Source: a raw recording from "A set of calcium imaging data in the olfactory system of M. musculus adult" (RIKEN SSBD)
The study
In vivo two-photon GCaMP imaging at several stages of the adult mouse olfactory system, comparing activity during nasal airflow (natural breathing, artificial sniffing or continuous flow) and during odors at several dilutions.

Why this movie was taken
It is one of many trials, here with increased nasal airflow (rates unknown) as the stimulus; a companion trial uses amyl acetate. The site is olfactory bulb glomeruli; that the signal is from mitral/tufted cell dendrites is inferred. GCaMP (variant not recorded) brightens when calcium rises. Both panels show the same 505 x 24 µm strip, 0.66 µm per pixel, enlarged 3x. Top, gray: fluorescence, lightly smoothed. Bottom: dF/F against the mean of 36-41 s, 4 µm blur: black no change, red +30%, yellow +80%, white +150% or more, blue -25%, cyan -50%. Frames are 0.111 s apart, each the mean of 3 scans, covering 36.0-63.9 s of a 70 s recording. Artificial sniffing, about 0.6 s per cycle, is inferred. Stimulus times are not recorded; onset near 43 s is inferred from other trials in the series, and the end is unknown. There is no motion or bleaching correction, so shifts or slow drift can mimic signal. No individual glomeruli are labelled.

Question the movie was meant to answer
Does calcium signal along the strip change when nasal airflow is increased, and if so where, when and in which direction?

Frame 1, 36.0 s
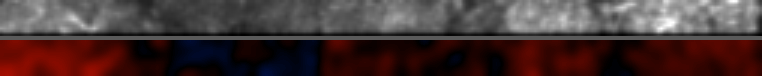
The strip crosses several glomeruli of the olfactory bulb, where sensory axons from the nose, sorted by odorant receptor type, excite the apical dendrites of mitral and tufted cells. GCaMP probably reports calcium in those dendrites, brightening when synaptic input and spiking let calcium in. Local periglomerular and short-axon cells normally inhibit the same dendrites (PMC6565375), so a glomerulus can be driven or suppressed. In other work, olfactory sensory neurons also respond to air pressure, and odorless airflow alone imposes a breathing rhythm on the rat bulb (PMC3027679). This trial asks whether stronger airflow changes that activity, and whether all glomeruli shift the same way.

The tissue is now in its pre-stimulus state, about 7 s before the inferred onset. Bright, textured patches of neuropil separated by dimmer gaps fit neighboring glomeruli, though resting brightness reflects GCaMP expression and focus as well as calcium. Calcium is not flat: the patch containing a thin, bent process, at the end away from the brightest neuropil, sits roughly 10-20% above its baseline mean, most other patches are raised by 4-9%, and the dim stretch beside it is close to its mean. This could be one phase of sniff-locked activity, but a single frame cannot exclude tissue movement or slow drift.

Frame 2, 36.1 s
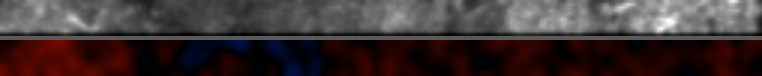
Calcium in the glomerular dendrites eases toward baseline over this 0.11 s, still well before the inferred airflow onset. The drop is shared rather than confined to one glomerulus: the patch with the bent process stays the most raised but falls from about 15% to 9% above its mean, most at its outer edge, and the brightest neuropil at the opposite end sinks from about 8% to 3%. The dim stretch between them stays close to its mean, so it does not follow the same decline.

A shared fall like this could be the waning phase of a sniff-driven calcium rise, as GCaMP unbinds and dendrites clear calcium between inputs. The tissue does not visibly shift sideways, so the fall is not simple lateral movement, although a small change in focal depth could still mimic it. The change is small enough to be frame-to-frame fluctuation; only its repetition at the sniff interval would support rhythmic drive.

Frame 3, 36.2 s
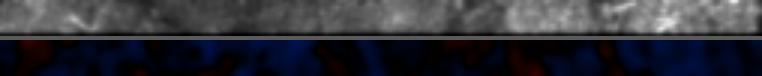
The calcium signal in the patch with the bent process keeps falling, from about 9% above its mean to just below it in 0.11 s. The brightest neuropil at the opposite end also slips from about 3% above its mean to 3% below it. The dim stretch changes less and ends about 2-3% low, so the patches now differ little from one another, with only small islands still raised.

A trough between sniffs could produce this, if receptor input pauses and the dendrites pump calcium out. The patch lost about 6 points in the previous step and 10 in this one, so this is a steady decline over at least 0.2 s rather than a sudden loss, and a GCaMP signal of this small size can follow it. The tissue shows no lateral shift, which favors calcium over sideways movement but does not exclude a change in depth. The airflow increase is still about 7 s away, so this is baseline fluctuation.

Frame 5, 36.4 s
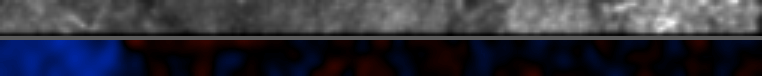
Calcium in the glomerulus with the bent process falls past its baseline mean, reaching about 9% below it at 36.3 s and 12% below at 36.4 s. From its elevated state at 36.0 s, the patch has swung from about 15% high to 12% low in 0.4 s. The brightest neuropil at the opposite end dips just as deeply, to about 10% below at 36.3 s, but is back at its mean by 36.4 s, while the dim stretch beside the bent-process patch stays near baseline.

The low region ends sharply where that dim stretch begins, and the bent process stays in place, so this looks more like one glomerulus losing drive than tissue shift, although a small focus change remains possible. The patch is probably in the trough of a sniff-locked cycle, when receptor input lapses and local inhibition may add to the fall. Because the brightest neuropil recovers about a frame sooner, glomeruli may differ in phase, but a repeat is needed to show rhythm.

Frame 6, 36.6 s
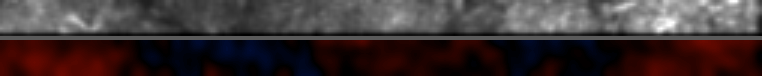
Calcium in the bent-process glomerulus rebounds in a single 0.11 s step, from about 12% below its baseline mean to about 9% above it. The brightest neuropil at the opposite end rises to about 7% above and part of the middle of the strip to about 3%, while the dim stretch beside the bent-process patch changes by only about 1%. This largely restores the 36.0 s pattern after about 0.56 s, close to the inferred 0.6 s sniff cycle.

A new volley of receptor input, driving calcium into mitral/tufted dendrites, would explain the fast rise. The bent process also sharpens as its patch brightens. If it belongs to the same responding cells, calcium alone would do this, but a focus change could contribute. Breathing-linked tissue movement could share the sniff rhythm, so timing alone cannot separate synaptic drive from movement. One return is only a first hint of a cycle, still before the inferred airflow increase.

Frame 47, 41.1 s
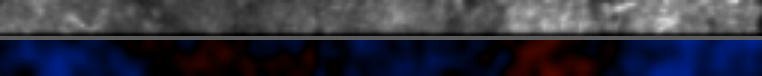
The glomeruli keep cycling around the same baseline, with no lasting change before the inferred airflow onset near 43 s. Since the first rebound the bent-process glomerulus has risen and fallen about seven more times at a steady 0.60 s, from roughly 13% below its mean to 13% above. In the latest cycle it climbs from about 10% below to 11% above and falls back to 7% below. This repetition supports the rhythm that one return only hinted at, so the swings are probably sniff-locked drive to mitral/tufted dendrites.

The brightest neuropil swings in near step with it, leading by about 0.05 s. The glomerulus just across the dark gap from that neuropil peaks about 0.1 s after it and is still slightly raised while both others have fallen, so glomeruli probably differ in phase, from receptor timing or local inhibition. Its level also wanders by several percent over seconds. The dim stretch beside the bent process moves opposite by only 1-2%. A uniform focus shift would not easily produce these staggered differences, but the bent process still sharpens at each high phase, so breathing-linked movement may contribute.

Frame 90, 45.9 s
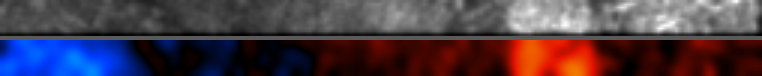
The glomeruli split into opposite states, as expected if the inferred airflow increase has begun. The baseline rhythm holds until about 43.6 s. The next volley then lifts the brightest neuropil to about 30% above its mean, and within 0.1-0.2 s the middle of the strip to about 19% and the glomerulus across the dark gap to about 33%. The bent-process glomerulus joins this first rise, peaking near 17%, but then keeps falling: about 15% below its mean by 44.4 s and 25-29% below from 44.9 s, with its rhythm nearly gone. At 45.9 s the glomerulus across the gap still cycles between about 25 and 40% above its mean, and the brightest neuropil from near baseline to about 24% above, falling before that neighbor.

Stronger airflow probably excites mechanically sensitive receptor neurons feeding the raised glomeruli. Because suppression follows one shared excitation, short-axon and periglomerular cells recruited by that volley may silence the bent-process dendrites, although failing receptor input could also lower them. The bent process has faded, so focus loss may deepen the drop. However, the decrease stops sharply at the dim stretch, which remains near baseline, so a uniform shift or bleaching is an unlikely full explanation.

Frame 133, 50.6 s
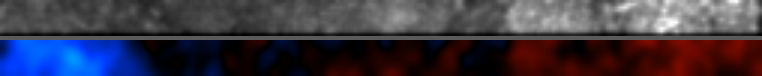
The excited and suppressed glomeruli now part ways in time. Calcium in the glomerulus across the dark gap from the brightest neuropil falls mostly between 46 and 47.5 s, from cycles peaking near 40% above its mean to cycles peaking near 18%, and apart from one stronger peak of about 24% near 49.3 s it is only about 5-15% above by 50.6 s. The middle of the strip also subsides, to swings peaking around 5%. The bent-process glomerulus is still about 26-30% below its mean, with only a residual ripple of about 4%. The brightest neuropil keeps cycling steadily, from near baseline to about 20% above it, so sniff-like drive to the bulb has not stopped.

The excitation has probably adapted, through fatigue of the receptor neurons or feedback inhibition of their terminals by periglomerular cells. The unchanged cycles of the brightest neuropil make an early end of the airflow less likely. Because suppression outlasts the neighbor's strong response, that glomerulus alone is unlikely to be sustaining it, weakening my earlier suggestion of lateral inhibition if that neighbor were its source. Inhibition from other glomeruli or reduced receptor input fits better, though a lasting focus change could still deepen the drop.

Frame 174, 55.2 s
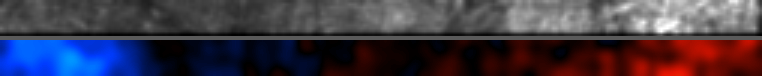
The bulb stays in a mixed state: one glomerulus is held low while its neighbors still follow each cycle. Calcium in the bent-process glomerulus remains about 26-31% below its mean throughout, so suppression has now lasted over 10 s. A small ripple of about 4%, one-sixth of its earlier swing, still keeps the 0.6 s rhythm, so drive is strongly reduced rather than abolished, or a little signal leaks in from active tissue nearby. The bent process stays faint, and the tissue does not move sideways enough to account for the loss, but a change in depth cannot be excluded.

The brightest neuropil swings from about 20% above its mean to near or slightly below it and back in roughly 0.6 s. The glomerulus across the dark gap peaks about 0.1 s later and falls more slowly. Its peaks wax and wane over seconds, near 7% at 51 s, 19% at 52.4 s, 5% at 53.5 s and 18% at 54.8 s, so its receptor neurons were probably not simply exhausted. Fluctuating input or feedback inhibition fits better. Lasting inhibition or lost receptor input could hold the bent-process dendrites low; the steady lifted cycles of the brightest neuropil suggest the airflow is still raised.

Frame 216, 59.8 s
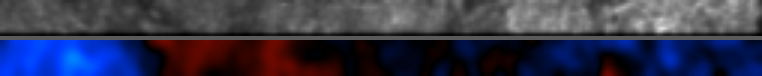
Excitation ends first and suppression outlasts it. The brightest neuropil makes its last lifted peak near 55.8 s; by 56.2 s it is below its mean, and its next peaks reach only about 5%, as the glomerulus across the dark gap drops below its mean in the same cycle. The dim stretch beside the bent process rises at that moment to about 5% above its mean and then stays about 4-8% above. The bent-process glomerulus, by contrast, stays about 30% below until about 57 s. Its rhythmic rebounds then grow with each cycle, until it lifts from about 27% below its mean to 17% below near 59.4 s, just after the brightest neuropil.

The abrupt, shared loss of excitation suggests that the airflow increase ended near 56 s, since adaptation would be expected to fade less synchronously. The brightest neuropil, after one or two weak cycles, is back to swinging about 8% either side of its mean. Each volley of receptor input seems able to reach the bent-process dendrites again, though lingering inhibition or slow recovery of input keeps their calcium low. The rise of the dim stretch may be released inhibition, and uniform bleaching cannot explain it. The bent process sharpens only slightly as its patch lifts, so focus may add to the rebound.

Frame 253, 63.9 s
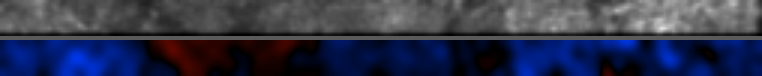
The bent-process glomerulus regains most of its rhythm, so the suppression is lifting. Its peaks climb cycle by cycle, from about 14% below its mean near 60 s to about 2% above it at 63.7 s, while its troughs recover more slowly, from about 25% to 19% below. The last swing, from 19% below to 2% above and back to 13% below, nearly matches its pre-stimulus size around a lower level. The brightest neuropil rises about a frame earlier, from about 8% below its mean to 8% above, as before the stimulus, while the dim stretch stays a few percent high and moves weakly opposite. The glomerulus across the dark gap stays near or slightly below its mean, apart from a brief rise to 9% near 63.1 s and a dip to about 11% below at the end, within the range of its pre-stimulus wandering.

Rhythm returns gradually over several seconds after the excitation ended, which fits an airflow increase that is over and a slow recovery in this one glomerulus. Each sniff-like volley can again drive the bent-process dendrites. The process is also clearer than during suppression, so regained focus may contribute. Overall, the inferred airflow increase probably excited the glomerulus across the gap and, more briefly, the middle of the strip, lifted the brightest neuropil's cycles and suppressed another reversibly, rather than shifting all alike.

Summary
Olfactory glomeruli receive receptor-neuron input from the nose; GCaMP here probably reports calcium in mitral/tufted dendrites, which local interneurons can inhibit. From 36.0 to about 43.6 s, the bent-process glomerulus rises and falls by about 13% either side of its mean every 0.60 s, consistent with sniff-locked drive. One stronger volley at 43.6-44.0 s then lifts most of the strip, including this glomerulus. Its calcium then falls over about 1 s and stays 25-30% below its mean, with its rhythm cut to about one-sixth, until about 57 s. Its cycles then grow back and are nearly restored by 63.9 s.

Other glomeruli respond differently. The one across the dark gap from the brightest neuropil reaches about 40% above its mean near 45 s, subsides from 46 s, waxes and wanes up to about 19%, and drops to baseline near 56 s. The middle of the strip is raised for only a few cycles. The brightest neuropil keeps cycling, with peaks lifted to 20-30% until 55.8 s. Stronger airflow therefore probably excites some glomeruli and suppresses another, through inhibition or reduced receptor input, while the sniff-like rhythm persists.

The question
Yes, calcium changes, in opposite directions along the strip, but the movie links this to airflow only partly. The cycling baseline is steady until 43.6 s. Excitation starts within one cycle near the brightest end, and the bent-process glomerulus switches low 0.3-0.5 s later. Excitation ends within one cycle near 56.1 s, about 12.5 s after it began, whereas suppression lifts only from about 57 s and over roughly 7 s. The abrupt, local, reversible changes argue against bleaching, and lateral movement is too small to explain them. In the companion amyl acetate trial at the same site, the bent-process glomerulus dips briefly and then rises, peaking 20-40% above its mean, over nearly the same period, while the middle and across-gap patches sit about 5-10% low. The polarity therefore depends on the stimulus, not on the place. Stimulus times are missing and focus change could contribute, so cause and exact size remain uncertain.

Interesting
1. The bent-process glomerulus follows the first volley, then loses its resting calcium and most of its rhythm within about two cycles. Inhibition recruited by that volley, or receptor input lost or blocked presynaptically, could do this; short-axon cells link glomeruli and can inhibit mitral cells directly (PMC6565375). The drop is clear; its cause is not. Imaging receptor terminals and dendrites together, with GABA receptors blocked locally and a calcium-insensitive marker for focus, would separate these.

2. The glomerulus across the dark gap peaks about 0.1 s after the brightest neuropil, before and during the response. Receptor timing, inhibition or different mitral and tufted contributions could explain this; in other work, putative tufted cells fire earlier in the sniff than mitral cells without odor (PMC7378796). Confidence is moderate: the lag repeats over many cycles but is about one frame. Unaveraged scans with recorded airflow would test it.

3. Excitation wanes, partly returns and then stops abruptly, while suppression holds and recovers slowly, so the two are probably not simply coupled. Confidence is moderate, given one trial and possible drift. Repeated airflow steps of different strengths and durations, with selective silencing of short-axon cells, would show whether they separate reliably.

